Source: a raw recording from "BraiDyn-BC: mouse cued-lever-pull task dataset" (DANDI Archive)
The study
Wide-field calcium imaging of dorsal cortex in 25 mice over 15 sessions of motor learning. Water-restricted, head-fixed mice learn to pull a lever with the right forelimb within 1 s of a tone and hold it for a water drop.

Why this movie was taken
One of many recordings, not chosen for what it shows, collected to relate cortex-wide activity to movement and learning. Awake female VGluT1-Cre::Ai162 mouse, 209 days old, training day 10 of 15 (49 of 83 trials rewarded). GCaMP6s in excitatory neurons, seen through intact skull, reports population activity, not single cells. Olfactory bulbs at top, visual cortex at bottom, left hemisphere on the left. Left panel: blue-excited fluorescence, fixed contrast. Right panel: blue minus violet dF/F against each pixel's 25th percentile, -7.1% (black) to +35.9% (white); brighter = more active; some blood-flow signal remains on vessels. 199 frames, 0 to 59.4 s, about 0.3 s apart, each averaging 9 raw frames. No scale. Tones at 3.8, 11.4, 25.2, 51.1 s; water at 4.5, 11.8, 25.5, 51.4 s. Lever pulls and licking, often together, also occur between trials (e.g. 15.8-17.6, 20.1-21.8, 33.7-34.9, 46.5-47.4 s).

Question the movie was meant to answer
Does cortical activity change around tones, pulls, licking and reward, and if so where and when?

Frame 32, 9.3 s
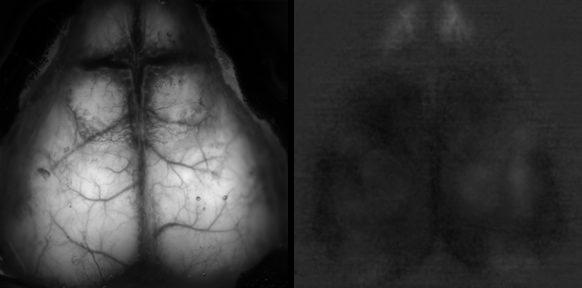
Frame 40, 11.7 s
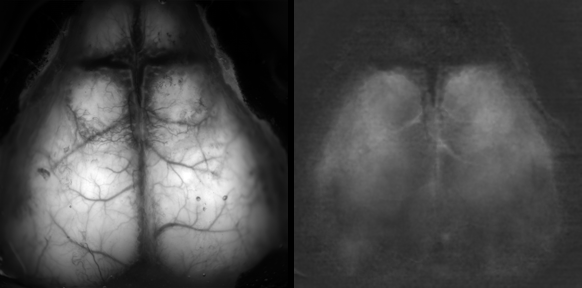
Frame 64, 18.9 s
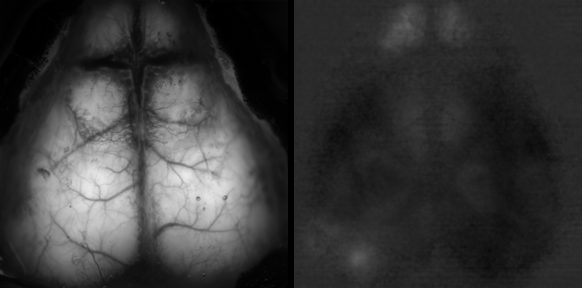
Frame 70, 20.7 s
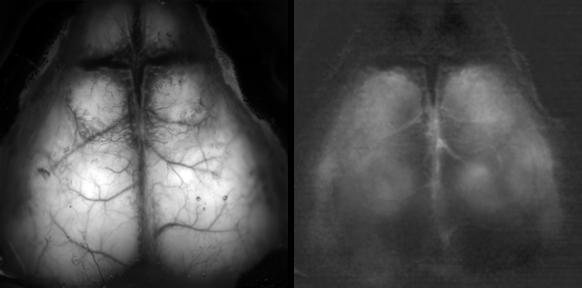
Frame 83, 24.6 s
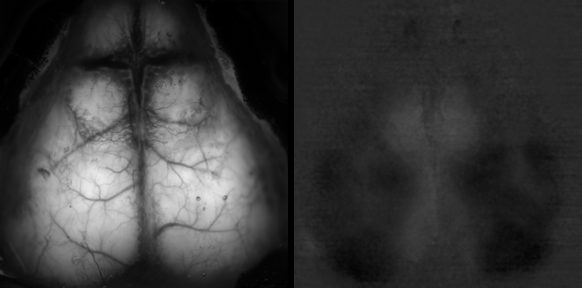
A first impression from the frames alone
Two lateralised parietal modes: left extends around reward, right extends in many uncued bouts. Frames: at 6.6-8.4, 15.0, 28.8 and 54.3 s, all after water, the left territory is elongated anterolaterally, with a small anterolateral hot spot at 15.0, 28.8 and 54.3 s, while the right is a compact round spot. The bout at 16.8 s, soon after a reward, looks similar. At 21.9, 32.1, 35.4, 39.0, 43.5 and 47.4 s, in uncued bouts, the right side instead extends anterolaterally. Averaging these would hide laterality, which may be why no consistent left dominance was found. Inference: left extension may be right-forelimb feedback during sustained lever contact or consumption, and right extension a left-limb or postural movement in a different kind of bout.

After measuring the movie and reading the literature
Paw hold tips brain activity to one side
In one mouse, a brain patch that probably serves the front paw started out about equally bright on both sides when the right paw pulled a lever, then stayed bright on the left while fading on the right in all four pulls longer than two seconds; other recordings gave mixed support.

A head-fixed mouse pulls a lever with its right paw while a fixed post is set for the left. The first reader saw a left pattern around reward and a right pattern in uncued bouts. Paw tracking and atlas registration, which the interpretation needs, are not in these files, so the cause is untested.

I centred the movie on its midline and compared mirrored regions. The left pattern is there at 6 of 6 named times, 1.6 to 7.9% dF/F above the right against about 0.7% noise. The right pattern is there at 3 of 6, near zero at two and reversed at one. The index is not bimodal, so "two modes" is not shown.

The new detail is timing. In 4 of 4 rewarded holds the patch starts nearly symmetric and is 4-6% left-dominant in the second half. Across long bouts the left is flat and the right falls: the compact right spot is what remains after its anterolateral part fades. Uncorrected blue shows the same, and so does a residual that removes any left-right gain difference (p=0.006). Averaging nine frames could not create it. Smaller effects also occur in barrel-like and frontal regions.

Repetition is uneven. Same mouse, day 3: 3 of 3 (p=0.001); day 5: 2 of 2 (not significant). Mouse 130: 5 of 6 (not significant). Mouse 116: 1 of 4. Without the main movie, 11 of 15 shift left, p about 0.04, but this fails at cut-offs of 1.3 and 2.5 s. I therefore claim it for this mouse only.

Reward is not excluded. The shift averages +2.4 in rewarded and +0.9 in unrewarded long holds, and in the main movie only 1 of 3 uncued long bouts ramps. Yet in mouse 130 all five unrewarded long holds shift left. Uncued short bouts are not consistently right-biased: 23 of 47 negative. Left bias also appears without pulls, for instance at 32.4 s, and among bouts defined by cortical activity only 13 of 20 overlapping pulls shift left. Specificity to holding is not established.

The likeliest reading, about even odds, is continuing right-forelimb feedback after a bilateral onset transient; posture, licking or reward remain rivals. The source text describes pull-related, slightly sustained sensorimotor signals but, in the passages read, no pull laterality; its Fig. 7c maps might show it. The nearest opened paper, PMC13485463, reports bilateral activation with modest contralateral bias during unilateral paw force. What is left as new is the drift of laterality within a hold. Full sessions with paw tracking could settle it.

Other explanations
1) Reward or consumption (the reader's framing), about 20%. Within-hold shift: rewarded 10/13, mean +2.4; unrewarded 6/9, mean +0.9; in main 4/4 against 1/3, so reward is not excluded. Against it: in mouse 130 all 5 unrewarded long holds shift left and the single rewarded one does not; mean L-R over long bouts is no smaller when uncued (2.0, n=9) than rewarded (1.2, n=13). Duration and reward are confounded in main (rewarded 3.0-3.9 s; uncued up to 1.8 s).
2) Posture, left paw or hindlimb movement, about 25%: explains L-R swings without pulls, the three right-dominant bouts in main, and -9.0 (day 5) and -9.9 (day 3) elsewhere. Testable only with paw tracking.
3) Haemodynamic over-correction, baseline or unequal gain, about 5%: raw blue r=0.91-0.94 and shift p=0.003 over all movies; gain 0.99-1.07 and residual unchanged. Residual blood signal in blue cannot be wholly excluded.
4) Processing or excerpting: averaging 9 frames (0.3 s) cannot make a 2-3 s sign-changing asymmetry; the 25th-percentile baseline adds only an offset or gain; 8-bit clipping is negligible in the ROI. But 60 s clips give few holds, so chance selection is a real concern outside main.
5) Two discrete modes: not supported.

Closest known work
Nearest: PMC13485463 (opened in passages), mouse unilateral forepaw force fMRI: largely bilateral sensorimotor activation with a modest contralateral bias (laterality effect not significant in the ANOVA). Same: unilateral paw force, bilateral cortex. Differs: BOLD with TR 2 s, no time course within a hold. Left as new: only the change of laterality with time inside a hold, seen mainly in one mouse.
PMC10097678 (opened in passages): mice hold a manipulandum with the right paw; passive displacement activates contralateral forelimb S1 in wide-field. Same: contralateral forelimb input while holding; differs: passive movement, and only the contralateral hemisphere in the map passage read.
PMC9833054 (opened in passages): water reaching, wide-field GCaMP, both hemispheres active; differs: reach peak amplitudes, no sustained hold.
PMC12307678 (opened): source.
PMC6510533 (abstract opening only): ongoing fluctuations are largely bilateral.
PMC12370711 (abstract opening only): bimanual lever-pull training.

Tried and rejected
Against or null: whole-bout mean L-R against duration, no relation in any movie but main. Late-hold minus other on day 5, fixed ROI: p=0.41; mouse 130: p=0.14. Late-hold maps: clear on day 3, scattered on day 5, weak in mouse 130, no matching patch in mouse 116. Duration cut-off 1.3-2.5 s: pooled without main p=0.11, 0.048, 0.041, 0.085. ROI moved +-12/15 px: others 7/15 to 12/15 positive, means +0.6 to +1.7; main 5/7 or 6/7. Activity-defined bouts: 13/20 with pulls, 1/4 without. Rewarded against unrewarded: +2.4 against +0.9. An earlier draft said reward was not the variable; withdrawn as too strong.
For: PCA of the L-R field, first component 62%; raw blue; gain-free residual.
Untestable here: paw tracking, force, atlas position, licking apart from pulling.

